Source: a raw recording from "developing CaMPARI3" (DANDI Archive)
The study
CaMPARI is a fluorescent calcium sensor that violet light converts permanently from green to red while calcium is high. Its fluorescence also dims reversibly when it binds calcium, the opposite sign to GCaMP. The authors expressed CaMPARI1 and candidate variants in mice with viral vectors and compared them by two-photon imaging of visual cortex.

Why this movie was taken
It is one of many recordings made to compare variants. Living mouse phpV14-1 (P60) expresses CaMPARI1 variant 14 after retro-orbital injection of a PHP.N-capsid virus; imaged at 950 nm, 110 µm deep by the recording's name, during visual stimulation (type and timing not stored). Left: fluorescence, fixed contrast. Right: same area, fall below each pixel's 85th percentile in units of estimated noise, 1 (black) to 10 (white), so dimming looks white. 150 frames over 59.6 s, each averaging 12 raw frames (0.4 s); 172x172 px crop of a 512x512 field, enlarged 2-fold, smoothed in space and time. Crop and excerpt were placed using the authors' traces, so not random. No scale. Motion and bleaching are uncorrected; movement, bleaching, stray light or vessel shadows can show, and faint flickering mottle is noise. The view may be rotated or mirrored.

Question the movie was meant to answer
Does the sensor's fluorescence change during visual stimulation, and if so where, when and by how much?

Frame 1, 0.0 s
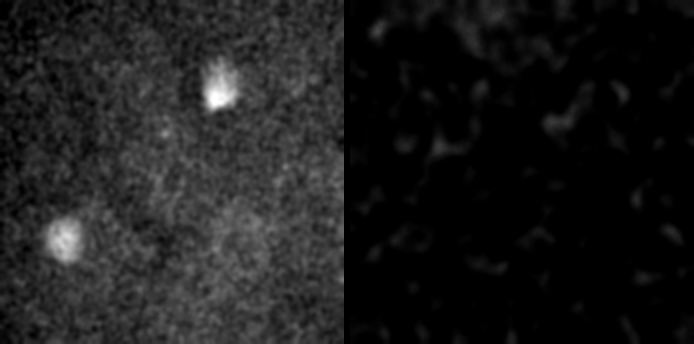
Two cell bodies, probably neurons near the top of layer 2/3, stand out in living visual cortex because they carry much more CaMPARI1 variant 14 than their surroundings. The dim haze between them is probably neuropil, unresolved dendrites and axons holding less sensor, and out-of-focus cells. Both bodies glow throughout with no clear dark nucleus, so the sensor may also enter the nucleus, or the optical section may be too thick to show its exclusion.

In visual cortex, a preferred stimulus makes a neuron fire, and calcium enters through voltage-gated channels. In CaMPARI, calcium-loaded calmodulin binds its partner peptide and shifts the fluorescent protein to a dimmer state, which recovers as pumps and exchangers clear the calcium. Activity should therefore appear as transient dimming, quick to start and slower to fade, without needing violet photoconversion.

At this moment neither cell shows a strong calcium response. The dimming map is nearly black, and its faint patches are scattered through the tissue like noise. A weak ring around one soma and a streak beside the other follow edges rather than filling the bodies, which fits slight tissue movement better than calcium binding. Both cells are probably near resting calcium, though whether a stimulus is on is unknown.

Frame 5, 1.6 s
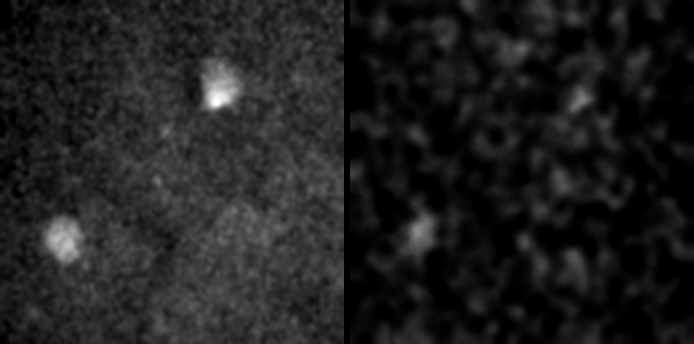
The neuropil and at least one of the two neurons are probably starting a calcium rise, because CaMPARI dims across the tissue after about 0.8 s and is still dimming at 1.6 s. The lower cell changes most. Its dimming builds from 1.2 s and now fills much of the soma, off-centre toward one side, rather than outlining its edge as before. That fits calcium entering during firing and loading the sensor's calmodulin. The upper cell shows only a smaller patch near its border, so its response is doubtful.

Fainter dimming is spread through the haze between the cells. Many dendrites and axons activated together by a stimulus could cause this, but so could a slight focus shift or a fall in stray light, which would also dim the somata. The lower cell's stronger signal doesn't settle this, since a brighter cell loses more light in a shared dimming. Recovery without a shift in position would favour calcium.

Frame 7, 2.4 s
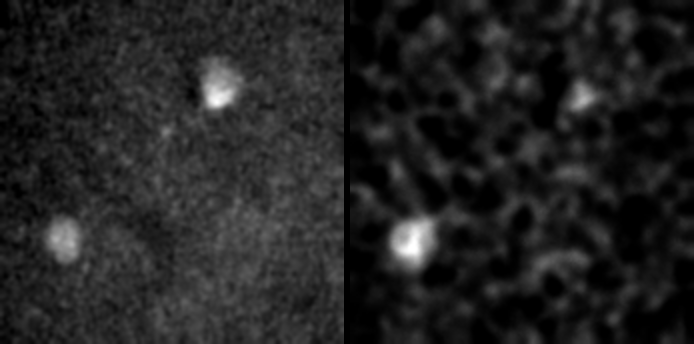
The lower neuron is now in a clear calcium response, probably a train of spikes whose calcium entry outpaces removal. Its dimming strengthens at each step from 1.6 to 2.4 s and spreads from the off-centre patch to the whole soma, while its fluorescence falls about 13% from its starting level without changing place. Such a build-up over about a second suggests calcium adding up across spikes, although slow sensor binding and the movie's smoothing would also stretch the rise.

The rest of the tissue dims too, but less. The neuropil has lost about 4% of its fluorescence since the start, beneath its flickering mottle, and the upper neuron about 5%, mainly in one patch. The neuropil loses more where it is brighter, and the upper neuron's fall is about what the same proportional loss would give. A shared loss of light, a slight focus shift or weak activity in many dendrites and axons could each cause this.

The lower soma, no brighter than the upper, falls about twice as much, so at least part of its dimming is its own. The two cells may prefer different stimuli, but the stimulus timing is unknown.

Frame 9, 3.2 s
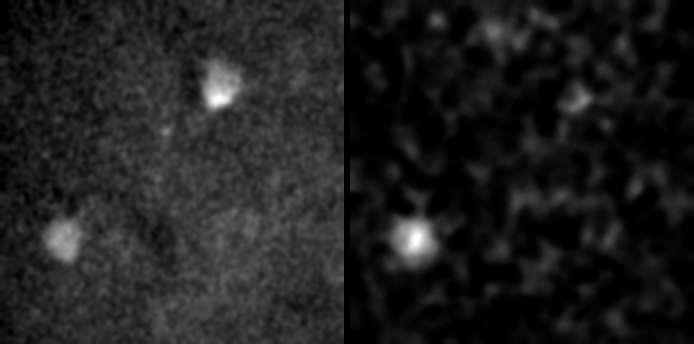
The lower neuron's calcium has stopped climbing and is held high, probably because entry during continued firing now roughly balances removal by pumps and exchangers. Its dimming stays strong and fills the soma from 2.4 to 3.2 s, with no clear recovery. Firing could also have ended already, with slow calcium release from the sensor sustaining the signal, and these frames cannot separate the two.

The strongest dimming now lies near the middle of the soma rather than off to one side. Calcium may have evened out through the cell, possibly including the nucleus, although the thicker middle also holds more sensor, and a small shift of the tissue could move the peak.

The upper neuron's patch weakens by 3.2 s to a partial crescent, leaving a brief weak response or tissue movement both possible. The neuropil mottle also fades while the lower cell holds, further evidence that its response is its own rather than shared light loss.

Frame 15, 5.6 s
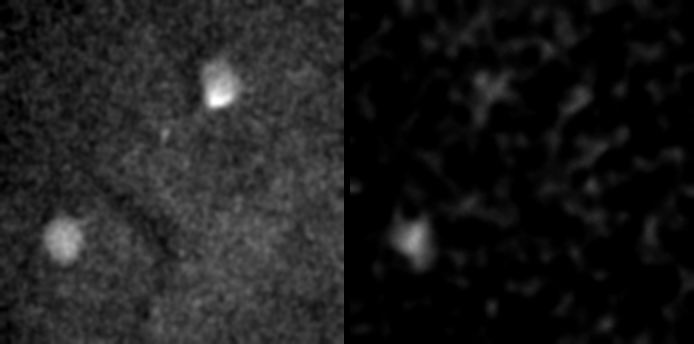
The lower neuron holds much of its calcium until about 5.2 s and is then clearing it, probably because firing has dropped or stopped and pumps and exchangers outpace entry. Its dimming eases only slightly from 3.6 s, rebounds a little around 4.8 s, then falls to roughly 60% of its peak by 5.6 s, while the soma regains brightness in nearly the same place. That return is the recovery I was waiting for, and it favours reversible calcium binding over bleaching. The decline is quick for this sensor family: purified CaMPARI1 releases calcium at about 0.3 per second, a half-time near 2.4 s (PMC6202339), so this variant, or the warm brain, is probably faster.

The neuropil stays about 3% dimmer through 4.8 s and recovers with the soma, so focus, shared light or input to many processes accompanies the response. A dark, curved band between the cells sharpens from about 4.8 s, probably a small blood vessel or its shadow, so the focus may have shifted slightly.

A thin tail of dimming also leaves the lower soma between about 4.0 and 5.2 s and fades as the soma recovers. It may be calcium in a dendrite, but the refocusing at that moment makes this doubtful. The upper neuron shows only weak edge patches.

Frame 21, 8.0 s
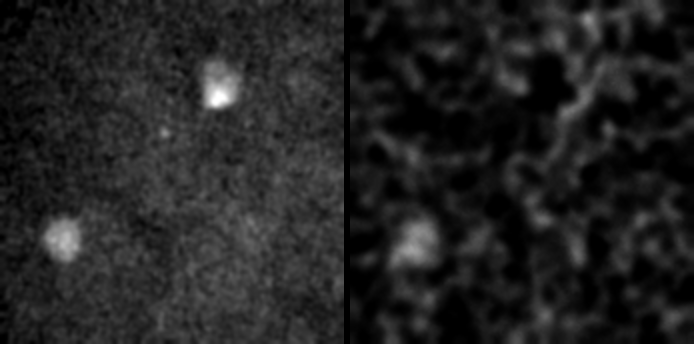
The lower neuron finishes clearing its first calcium load, then probably begins a second response. Its dimming is nearly gone by 6.4 to 6.8 s as the soma regains brightness, so pumps and exchangers have returned it close to rest and the sensor has released its calcium. The cell still looks quiet at 7.2 s, then dims from 7.6 s and across most of the soma by 8.0 s, by about 9%, though less than at its earlier peak.

The neuropil follows a similar course, quiet at 6.4 to 6.8 s and then about 4% dimmer by 8.0 s. An equally deep tissue-wide dip came with the first onset about 6 s earlier, so a repeated stimulus driving many dendrites and axons is plausible. A focus shift remains a rival, because the vessel-like band and a short process beside the lower soma fade together. The soma also dims about twice as much on one flank as on the other and shifts very slightly, so movement shapes part of its signal. The upper neuron dims a few per cent, with a streak at its edge, no more than the shared loss would give.

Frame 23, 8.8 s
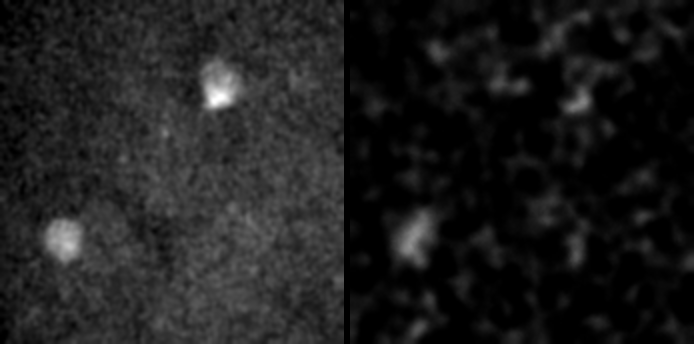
The lower neuron's second calcium rise, if it is one, is weaker than the first and only starting to wane. Its fluorescence holds about 9% below its level at rest at 8.4 s and still about 8% below at 8.8 s, while the dimming map narrows to a slanting strip along one side. That is roughly two-thirds of the first response's depth, which a shorter burst of spikes could produce.

The neuropil separates from the soma over the same 0.8 s. It recovers about half of its dip and its mesh fades, and the dark vessel-like band beside the lower cell becomes clearer again, so a brief focus shift is at least as likely as widespread stimulus-driven activity for the shared part. The soma's contrast over its immediate surroundings stays almost unchanged meanwhile. Its dimming is larger than a shared loss of light would give and outlasts it, which favours some calcium of its own. Calcium spreading through a soma should not leave one side brighter, so slight sideways movement probably adds to the strip.

The upper neuron keeps only a small patch at its border, not a convincing response.

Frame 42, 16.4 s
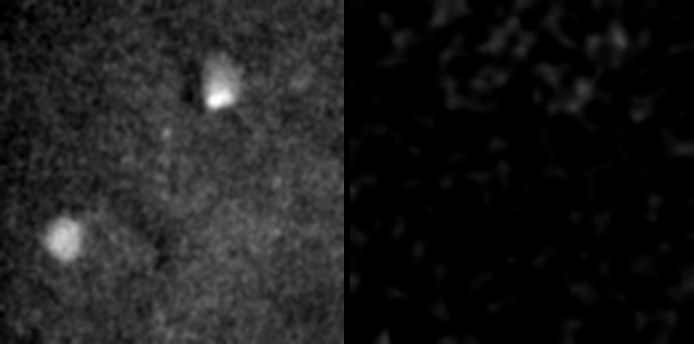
The lower neuron has cleared its remaining calcium and is probably resting. Its dimming shrinks slowly, to about half by 10.0 s, and is nearly gone by 11.2 s. The map measures dimming from each pixel's own bright level, so a near-black soma means that most of its sensor is back in the bright, calcium-free state. Such full recovery argues against bleaching or permanent photoconversion as the cause of the first large dimming.

The neuropil dims again by about 2% around 12.4 s, and the soma by a few per cent, but its contrast over its surroundings does not change and the soma does not stand out in the faint mesh. The soma is fully bright again by 14.0 s. The earlier mesh is therefore weaker evidence of a stimulus driving both together; slight focus changes or weak local activity could each produce it.

The upper neuron keeps a bright cap at one end, perhaps concentrated sensor, and only flickering edge patches, so no calcium response is convincing.

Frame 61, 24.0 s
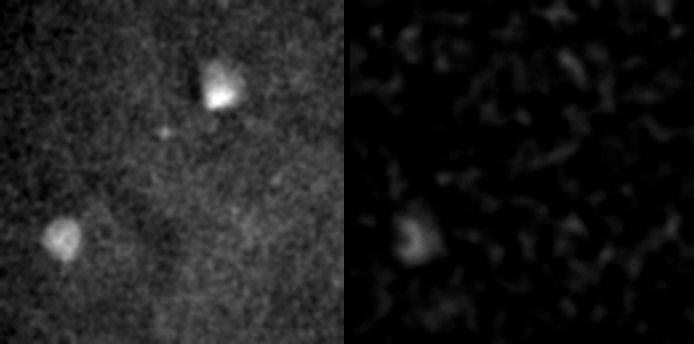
The lower neuron stays near rest at first, perhaps takes on a little calcium in the middle of this interval, and probably starts a new calcium rise at its end. From about 18.0 to 21.2 s its soma sits roughly 4 to 6% below its bright level while the neuropil changes by less than 1%, so shared light loss does not explain this shallow dip. A few spikes could. The faint patch is irregular and runs past the cell border, however, and slight movement remains about as likely.

The soma is bright again at 22.4 to 22.8 s. It then dims from about 23.6 s and is some 7% fainter by 24.0 s, as renewed firing and calcium entry would produce. Every part of the soma has dimmed, though the map shows it most clearly as a crescent. The neuropil falls by only 1 to 2% over the same time, much less than at the first onset, so here the soma leads the tissue. The vessel-like band blurs slightly, and refocusing may contribute; filling of the whole soma while the tissue holds still would favour calcium.

The upper neuron changes outline without convincing dimming.

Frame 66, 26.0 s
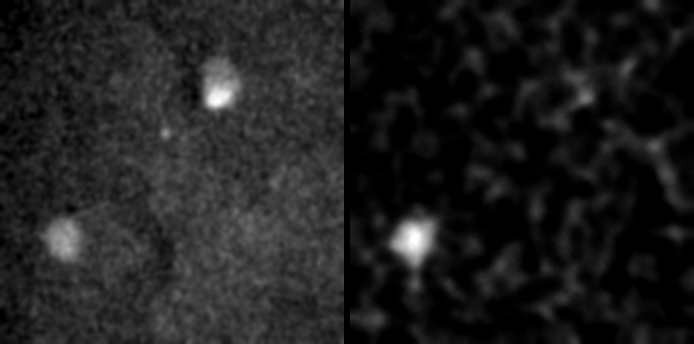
The lower neuron is in a second strong calcium response, probably driven by a new train of spikes. Its dimming fills the soma by 24.4 s, climbs fastest until about 24.8 s, then more slowly to its strongest in this interval at 26.0 s, when its fluorescence is about 13% below its level at 22.4 to 23.2 s and the cell sits in nearly the same place. The whole soma has darkened, which is the test I asked for and favours calcium entry outpacing removal. Because the cell recovered fully after the first response, this also shows that its sensor can respond repeatedly.

A thin dimming tail leaves the soma from about 25.2 s and is clear by 26.0 s, on the same side as the tail late in the first response. Its return makes calcium in a dendrite somewhat more plausible, though no matching process is evident in the fluorescence. A different process beside the soma and the vessel-like band grow clearer, so a slight focus shift may shape the signal's outline.

The neuropil has dimmed by about 2% and the upper neuron by about 5%, gradually. That is about what a shared loss would give in both, so neither shows a convincing response of its own.

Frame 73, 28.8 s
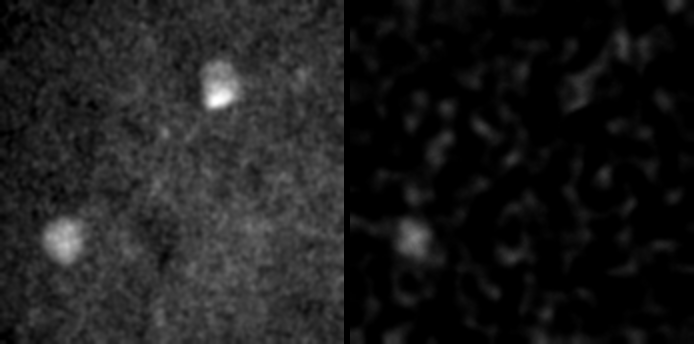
The lower neuron holds its calcium high, then clears it, probably because firing has slowed or stopped and pumps and exchangers now outpace entry. Its dimming grows slightly to a plateau from about 26.4 to 27.2 s, is weaker by 28.0 s and falls to about half its peak by 28.8 s, while the soma brightens again in nearly the same place. The remaining dimming still covers most of the soma rather than one edge, so calcium unbinding explains this decline better than movement.

The rise, hold and fall resemble the first large response, which began about 23 s earlier, and each stays above half of its depth for roughly 4 to 5 s. A repeated stimulus could drive both, but two events without stimulus timing cannot show it.

The neuropil and upper neuron dim mildly alongside, by about 3% and 6% at the plateau, and the neuropil recovers most of this by 28.8 s. As in the first response, a shared loss of light, focus change or weak widespread activity accompanies the lower cell's much larger change. The thin tail shortens from 26.4 s and is gone by 28.0 s, before the soma recovers. A thin dendrite would clear calcium faster, but a slight focus change is as likely, since the vessel-like band also changes.

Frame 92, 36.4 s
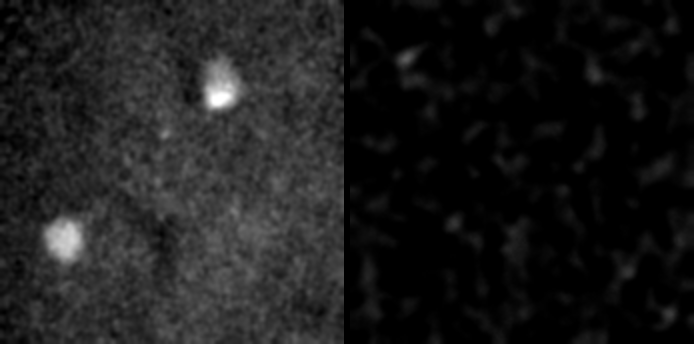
The lower neuron finishes clearing its second calcium load and then probably rests. Its dimming shrinks to a faint patch by 30.0 s and is gone by 31.2 s, so pumps and exchangers have lowered calcium enough for most of the sensor to release it. This second full recovery again argues against bleaching or lasting photoconversion. From the plateau, clearance takes roughly 4 s, more gradual than the drop that ended the first response.

The whole tissue then dips again. Within about a second the neuropil falls by roughly 3% from its brightest level, the lower soma by about 4% and the upper neuron by about 4%, and all recover by 34.0 s. The dip that followed the first recovery also came about a second after it, but there the lower soma fell twice as far. Here its contrast over its surroundings does not change, so focus or shared light explains this one better than spikes.

The lower soma ends the interval at its brightest so far, with no sign of calcium. The upper neuron's faint patch at 30.0 s and ring at 32.8 s do not last and are not convincing as calcium.

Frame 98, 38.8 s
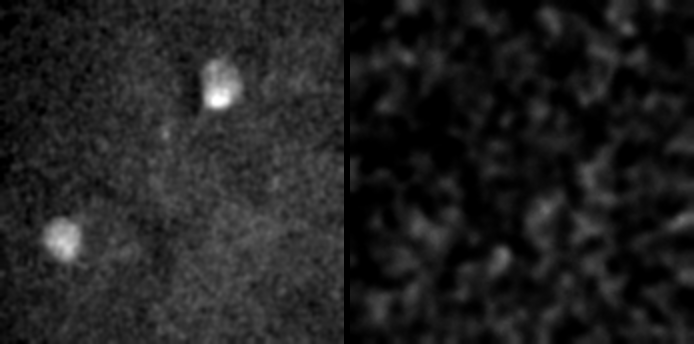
The whole tissue dims at the end of this interval, the lower neuron with it, but without a clear calcium response of its own. The lower soma is bright at 36.4 s, dips by a few per cent around 37.2 s and recovers by 38.0 s, when the tissue is nearly silent. A dimming mesh then appears at 38.4 s and strengthens by 38.8 s, as the neuropil loses about 3%, the lower soma about 6% and the upper neuron between 2 and 3%.

The neuropil's loss is larger where it is brighter, and the lower soma's is about what such a proportional loss predicts. A shared loss of light or slight focus shift can therefore explain much of it, and the vessel-like band blurs over the same 0.8 s. The upper soma dims less than expected, so the change is not uniform. Dendrites and axons driven by input too weak to make these two neurons fire strongly remain a rival, as does a small calcium load in the lower cell.

The two large responses also began with an off-centre patch and a tissue-wide dip, so a third could be starting; dimming that deepens and fills the lower soma would show it.

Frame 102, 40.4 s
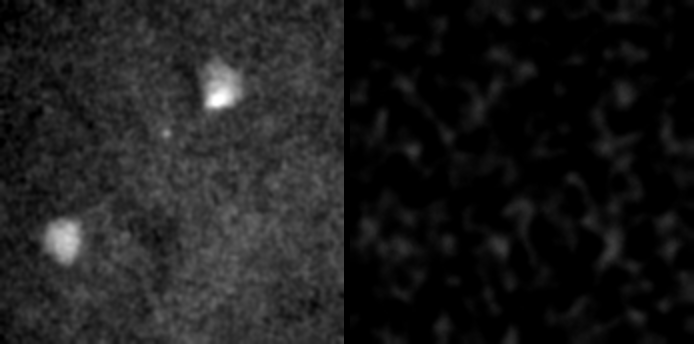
The tissue's dimming proves brief, and the lower neuron shares it without going on to a third large response. The mesh strengthens to 39.2 s, when the neuropil is about 4% and the lower soma about 7% below their levels at 38.0 s, stays widespread at 39.6 s, then falls quickly. By 40.4 s both have regained more than half of the loss. The lower soma reaches only about half the depth of its large responses, dims mainly on one flank and leaves its centre less affected. Calcium rising through the cytoplasm should fill the soma, so this is not a convincing spike response, though a small load cannot be excluded.

A shared loss of light or small focus shift explains most of it, because the upper soma's cap and the small bright spot between the cells look sharper as the mesh clears. Weak input to many dendrites and axons could look alike. An off-centre patch and a mesh therefore do not reliably precede strong firing.

One compact spot of dimming outlasts most of the mesh, fading only by 40.4 s. It lies beside the dark vessel-like band, with no bright process evident there, so slight vessel movement or a change in its width probably explains it better than calcium in a single neurite.

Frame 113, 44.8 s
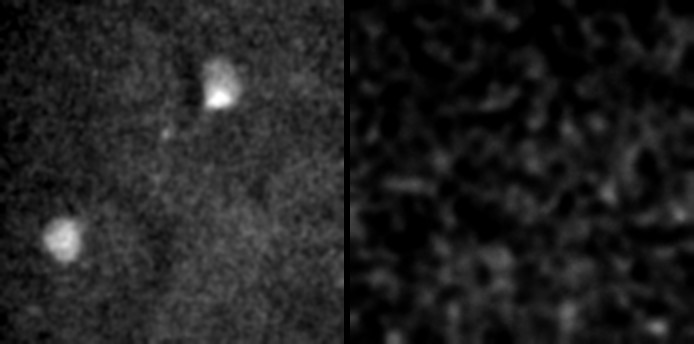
Both neurons stay near resting calcium for most of this interval, and the whole tissue begins to dim at its end. The lower soma recovers from the preceding dip by about 41.2 s and is brightest at 43.2 to 43.6 s, about 3% above its earlier bright level, so most of its sensor is calcium-free. By 44.8 s it has slipped back about 4% from that high. The upper soma gives no convincing response either.

The neuropil is almost silent at 41.2 and 43.2 s, then dims in a widespread mesh by 44.8 s, by nearly 4%, as deep as its earlier dips. Weak input to many dendrites and axons could produce this. A focus shift is at least as likely, because the vessel-like band blurs and a dark notch beside the upper soma, present from 42.0 to 44.0 s, weakens as the mesh appears. A small patch beside that band at 42.0 to 42.4 s fits vessel movement better than neurite calcium.

The mesh alone does not predict strong firing. If the roughly 23 s spacing of the two large responses reflects a repeated stimulus, the lower neuron should dim again near 47 s.

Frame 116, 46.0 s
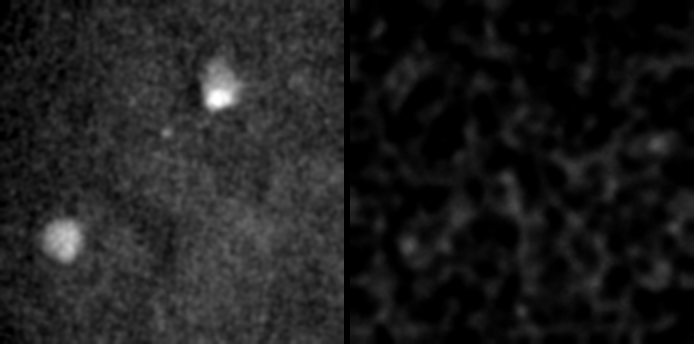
The lower neuron dims modestly over this interval, which could be a small calcium rise. Its fluorescence falls about 4% more after 44.8 s, to some 8% below its high at 43.2 to 43.6 s, and by 46.0 s the loss is deepest at the centre of the soma and reaches most of the rest. The map makes it look fainter than this because the cell had just been unusually bright.

The neuropil is near the bottom of its own dip at 44.8 to 45.2 s and has regained about a third of it by 46.0 s, when a mesh still remains. The upper neuron loses only 2 to 3%. A shared loss of light or focus change therefore accounts for much of the lower soma's fall, but the soma keeps its loss while the tissue starts to recover. That lag and the central dimming leave room for a few spikes near the time I had expected a response. At about half the depth of the two large events, it is not a convincing third.

The vessel-like band darkens and the upper soma's cap and the small bright spot sharpen, so focus is changing. A thin line of dimming follows the band, fitting the vessel's edge shifting rather than a calcium rise in a neurite.

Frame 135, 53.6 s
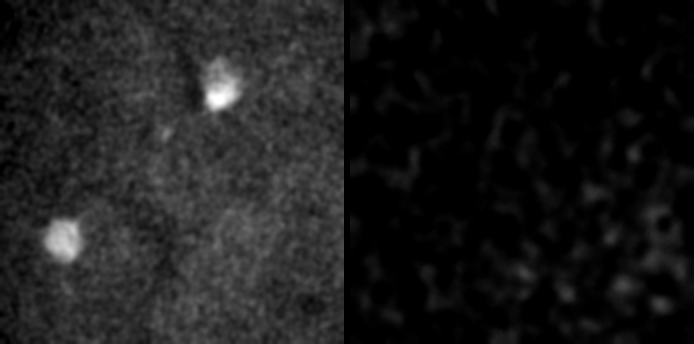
The lower neuron returns towards resting calcium and gives no third strong response. Its modest dip fades between 46.4 and 48.0 s, and the soma then dims again by 4 to 5% at 49.2 s before regaining full brightness by 51.6 s, where it stays to 53.6 s. The second dip comes with a loss of nearly 3% in the neuropil, so slight focus or shared light changes explain it at least as well as a few spikes. The two large responses were about twice as deep and stayed deep for seconds.

The missing large response weakens my suggestion that a stimulus repeating about every 23 s drove both. In related two-photon CaMPARI work, eight grating directions were each shown for 4 s with 4 or 8 s of grey (PMC9871923), so one cycle lasted a minute or more; if that was done here, the two events answered different directions. Trial-to-trial variation or spontaneous firing also remains possible. Sensor failure is unlikely, because the soma recovers its brightness after each dip.

The neuropil otherwise shows only faint patches and small rings that change place between frames, as noise would. The upper neuron also remains without convincing dimming.

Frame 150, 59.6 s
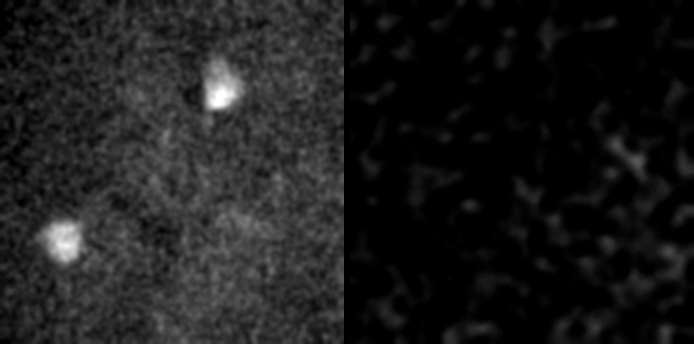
Both neurons stay near resting calcium to the end of the excerpt and even brighten. Between 56.0 and 58.8 s the lower soma gains about 7% and the upper one a few per cent, while the neuropil returns to its usual level. Lower resting calcium would brighten this sensor, but a slow focus drift is at least as likely, because both somata brighten and the upper one has shifted slightly. Neither cell dims. The neuropil's faint patches almost vanish at 56.8 s, then return in new places. The weak mesh at 59.6 s comes as the lower soma's outline changes slightly and the fluorescence looks grainier, so noise or slight movement explains it better than activity in dendrites and axons.

Across the movie, only the lower neuron gives convincing strong calcium responses, two of them, each dimming the whole soma by 13 to 15% for 4 to 5 s and then reversing fully. Smaller dips near 8, 39 and 46 s are partly shared with the tissue, and only the first clearly exceeds it. About 28 s without another strong response, beside a bright sensor, suggests sparse firing rather than bleaching or sensor failure. Whether the visual stimulus drove the two responses remains open, and these percentages cannot give the calcium concentration.

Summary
In visual cortex, spikes admit calcium through voltage-gated channels. Calcium-loaded calmodulin in CaMPARI then binds its partner peptide and dims the fluorescent protein until pumps and exchangers clear the calcium. Here only the lower of two bright cells, probably layer 2/3 neurons, does this strongly and convincingly. Its soma begins dimming at about 1.2 s, is about 13% dimmer by 2.4 s, holds most of that to about 5.2 s and recovers by 6.8 s. A weaker dip from 7.6 s, about two-thirds as deep and gone by 11.2 s, exceeds the tissue's own dip and may be a shorter burst. A second strong response starts at about 23.6 to 24.0 s, peaks at about 26.0–27.2 s and clears by 31.2 s. Smaller dips follow near 32, 39, 46 and 49 s, largely shared with the tissue. The soma is brightest near 58.8 s, so its sensor was neither bleached nor exhausted. The neuropil dims by 3 to 4% several times, including during both large responses, and the upper neuron often dims mildly with it. Focus shifts or shared light explain this at least as well as activity.

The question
The movie answers the question partly. The sensor's fluorescence clearly falls and recovers in the lower soma, twice, about 23 s apart, each time staying past half depth for 4 to 5 s. The fall is about 13% in the first response and about 14 to 15% at the peak of the second, or 25 to 29% of the soma's excess over its immediate surroundings. In the first response, an equally bright neuron fell by about 5%, as a proportional loss shared by the tissue would predict, so part of the lower cell's fall may be shared. The percentages are also minima if the camera signal contains an offset. Without stimulus times, I cannot say whether vision drove either response, and no third strong one came near 47 s, only a modest dip at about 46 s. The whole field of another recording in the set brightens and dims every 8 s, as stimulus-locked light or activity might, but the tissue dips here follow no such rhythm. The excerpt was chosen using traces, so one responder of two is not a response rate.

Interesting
First, the upper cell gives no clear response of its own although it is at least as bright, and it keeps a bright cap. It may prefer another stimulus, fire rarely, or hold aggregated, unresponsive sensor. I am confident of the lack of a convincing response, not of its cause. Varied stimuli, a cell-attached recording and later histology could separate these.

Second, the two large responses share a duration: a rise over one to two seconds, a hold of about three seconds, and a decline. The first ends within about 2 s and the second over about 3–4 s. Similar spike trains or slow sensor kinetics could impose this; purified CaMPARI1 releases calcium with a half-time near 2.4 s (PMC6202339), slower than either decline, so this variant or the warm brain is probably faster. My confidence is moderate, with only two events and smoothing. Simultaneous electrophysiology with unsmoothed imaging would test it.

Third, a thin tail of dimming leaves the lower soma on the same side in both large responses, at about 4.0 to 5.2 s and 25.2 to 27.2 s, and in the second it vanishes before the soma recovers. A thin dendrite clearing calcium faster could do this, and its recurrence helps, but my confidence is low because no matching process is evident and focus shifted both times. Fast volumetric imaging with a calcium-insensitive structural marker would test it.

